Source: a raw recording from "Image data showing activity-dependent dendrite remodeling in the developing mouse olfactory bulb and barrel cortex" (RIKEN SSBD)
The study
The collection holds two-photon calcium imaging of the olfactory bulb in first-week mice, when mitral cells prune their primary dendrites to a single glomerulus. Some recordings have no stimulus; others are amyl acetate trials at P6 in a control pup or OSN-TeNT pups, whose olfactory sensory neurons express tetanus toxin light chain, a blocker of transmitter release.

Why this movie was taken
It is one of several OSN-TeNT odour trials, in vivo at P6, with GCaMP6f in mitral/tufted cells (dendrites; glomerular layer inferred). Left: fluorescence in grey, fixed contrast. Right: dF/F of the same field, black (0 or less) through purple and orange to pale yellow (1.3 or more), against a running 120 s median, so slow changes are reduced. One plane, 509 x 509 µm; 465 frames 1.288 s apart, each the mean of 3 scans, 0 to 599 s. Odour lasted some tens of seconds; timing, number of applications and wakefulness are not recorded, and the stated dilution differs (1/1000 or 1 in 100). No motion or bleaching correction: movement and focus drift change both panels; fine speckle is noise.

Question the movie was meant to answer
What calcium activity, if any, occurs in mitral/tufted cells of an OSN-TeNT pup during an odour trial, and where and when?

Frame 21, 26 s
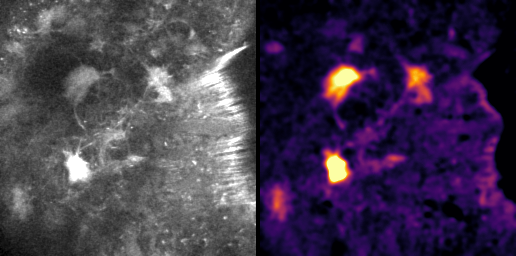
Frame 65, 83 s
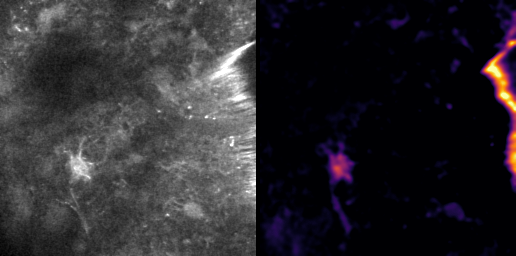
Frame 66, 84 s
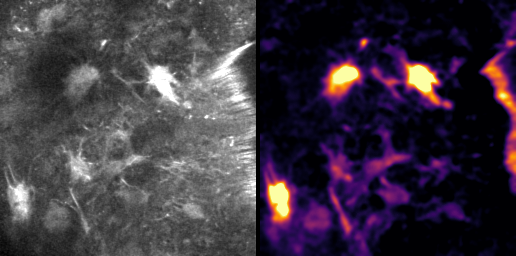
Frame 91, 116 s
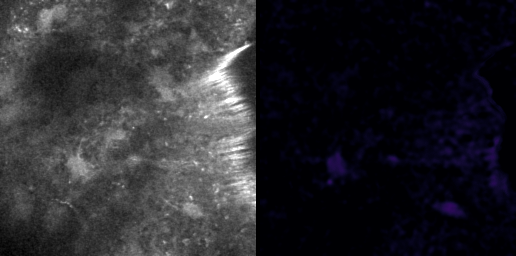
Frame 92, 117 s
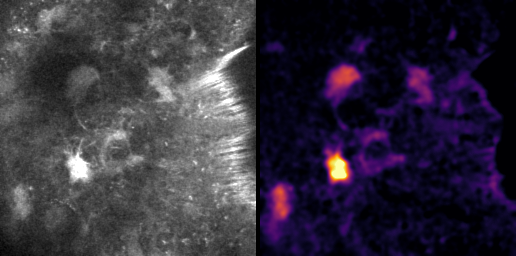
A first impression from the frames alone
The 'irregular' bursts may be phase-reset by the 120 s stimulus. Calculated from the burst times in the notes: after the margin events at 31, 151, 271, 391 and 511 s, the first burst follows 19, 14, 13, 27 and 23 s later, and the second at 53, 41, 54, 57 and 49 s. No burst starts in the first 13 s. Ten of 14 bursts fall 13 to 57 s after an event; later ones are sparse (71, 86, 107, 115 s). The two longest silences end 13 and 23 s after an event. The notes treated the bursts as independent of the stimulus because they do not coincide with it. Inference: the stimulus may briefly suppress the intrinsic burst generator and then restart it, so input could shape spontaneous activity without driving it directly. This is a post hoc pattern in only five cycles, and minimum burst spacing could create part of it.

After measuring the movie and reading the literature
Do two-minute stimuli reset spontaneous bursts? Unproven
In one newborn mouse, spontaneous bursts in the olfactory bulb restarted 13 to 28 seconds after each of five regularly timed events, but five events in one movie, with the result resting on one weak burst, cannot separate a real reset from chance spacing.

The tests that would settle this could not be run: 0 of 3 other movies opened contains bursts, and no unstimulated or jittered recording was offered. What follows concerns one field, five events and 14 bursts.

The bulb of this P6 pup shows two kinds of activity. Several glomerular tufts fire together every 26-86 s, and two clusters at the upper margin light up five times, 120 s apart. The reader asked whether the second resets the first.

The description is right. Bursts detected without reference to the events match the reader's 14. First bursts follow the events by 13-28 s and second bursts by 42-58 s. In 5 of 5 events the calcium rise coincides with, or follows by one frame, a dark row band, 93 frames apart. The loss is about a third, as if one of three averaged scans lost those rows (inference). Two of the five times are also disturbed in Pup1 Image0003. The events are therefore externally timed, or a reflex to something that is (inference); odour, air flow, valve jolt and startle remain possible.

The interpretation does not follow securely. A window of 11.6 s is empty 71% of the time, so five empty windows are unremarkable (p 0.15-0.20). What is unusual is the joint consistency of first and second latencies: p 0.003-0.010 against renewal surrogates, while backward latencies are not clustered (p 0.85). A reset would look like this. But the statistic was suggested by the data; 13% of grid phases do as well; periods of 130-132 s fit as well; and removing one weak burst at 282 s takes p to 0.26. I put chance alignment at about 65%.

The proposed suppression is not supported. One burst in full flow collapses within a frame of event 1, but a later burst ends as fast without any event. The tuft beside the ring, itself in the assembly, is active 2-7 s after 3 of 5 events. After the two events with nothing close before them, raw brightness of 4 of 4 tufts stays within the range of ordinary quiet times.

Averaging and the running baseline can alter the dark band and small dF/F offsets, but not latencies of this length.

The laboratory's review says this spontaneous activity arises in the bulb and is independent of sniffing and naris occlusion. The nearest interaction result is in adult rats, where brief odour often starts long mitral bursts from silence. I found no report of resetting in pups, but could not read the primary paper.

A decisive test needs jittered stimuli, empty-valve trials and dozens of cycles in a bursting field, with the burst threshold fixed beforehand.

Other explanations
1. Stimulus inhibits and then resets the intrinsic generator (about 18%). For: forward-only tightness; the burst begun at 26 s collapses in one frame after event 1 (field tuft 2.16 to 0.19, edge tuft 1.27 to 0.23). Against: that is 1 of 1 burst in full flow at an event, and the burst at 533 s ends as fast with no event; the tuft beside the ring is active 2-7 s after 3 of 5 events; no suppression in raw brightness after the two clean events. The slightly lower dF/F after events in a check (20 frames) is not independent support, because the running baseline and preceding bursts affect it.
2. Reset through a jolt, startle or arousal rather than olfactory input (about 14%). For: a sharp disturbance in 5 of 5 event onsets, with what looks like a damped tail in frames 117 and 303. Against: wakefulness and movement not recorded; disturbance seen in only 2 of 5 grid times in Pup1 Image0003, where there are no bursts to reset.
3. Focus or movement hides bursts after events (under 5%). In-plane shifts below 1.6 pixels; the band lasts one frame; margin and ring structures stay visible. Focus shifts were not measured directly.
Data handling: three-scan averaging probably turned a blanked scan into the one-third dimming (inference), and 1.288 s frames limit onset precision; neither can create latencies of 12-28 s. The running median affects dF/F baselines, not large burst onsets.

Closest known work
Nearest: PMC4254087 (opened): mitral cells of anaesthetised adult rats burst for over 100 s; brief odour in silent periods often starts a long burst, erratically, with no clear effect in an active period; the discussion says brief inhibition can interrupt bursts and only prolonged inhibition ends them. Same: sensory input interacting with slow intrinsic bursts. Differs: adult, intact input, triggering rather than a 12-28 s delay. Left as new, if real: delayed restart in a neonate.
PMC11873734 (opened in part): same preparation and spontaneous activity; no reset.
PMC6620393 (opened in part): in slices, nerve input mainly inhibits vasopressin cells; no slow rhythm reset.
PMC4947052 (opened in part): bursting hippocampal cultures; cites low-frequency stimulation changing inter-burst intervals; other tissue.
PMC3778317 (not opened, abstract only): basal forebrain stimulation changes mitral/tufted firing for 2-35 s; adult.

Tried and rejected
Circular resultant at 120 s: R 0.22-0.29, p 0.016 to 0.37 depending on detection and null; in the wrapped-shift null it is almost independent of event phase, so not used. First grid scan wrongly returned 0% because idealised spacing moved the sum just past the cut-off; redone with measured spacing, 13%. Burst collapse at event 1 as proof of suppression: one case, matched at 533 s. Template correlation as a motion index: it also falls during bursts. Raw brightness after events 1, 4 and 5 is confounded by a burst or minor event just before, so only events 2 and 3 were used. Odour-locked calcium in the other three movies: none.

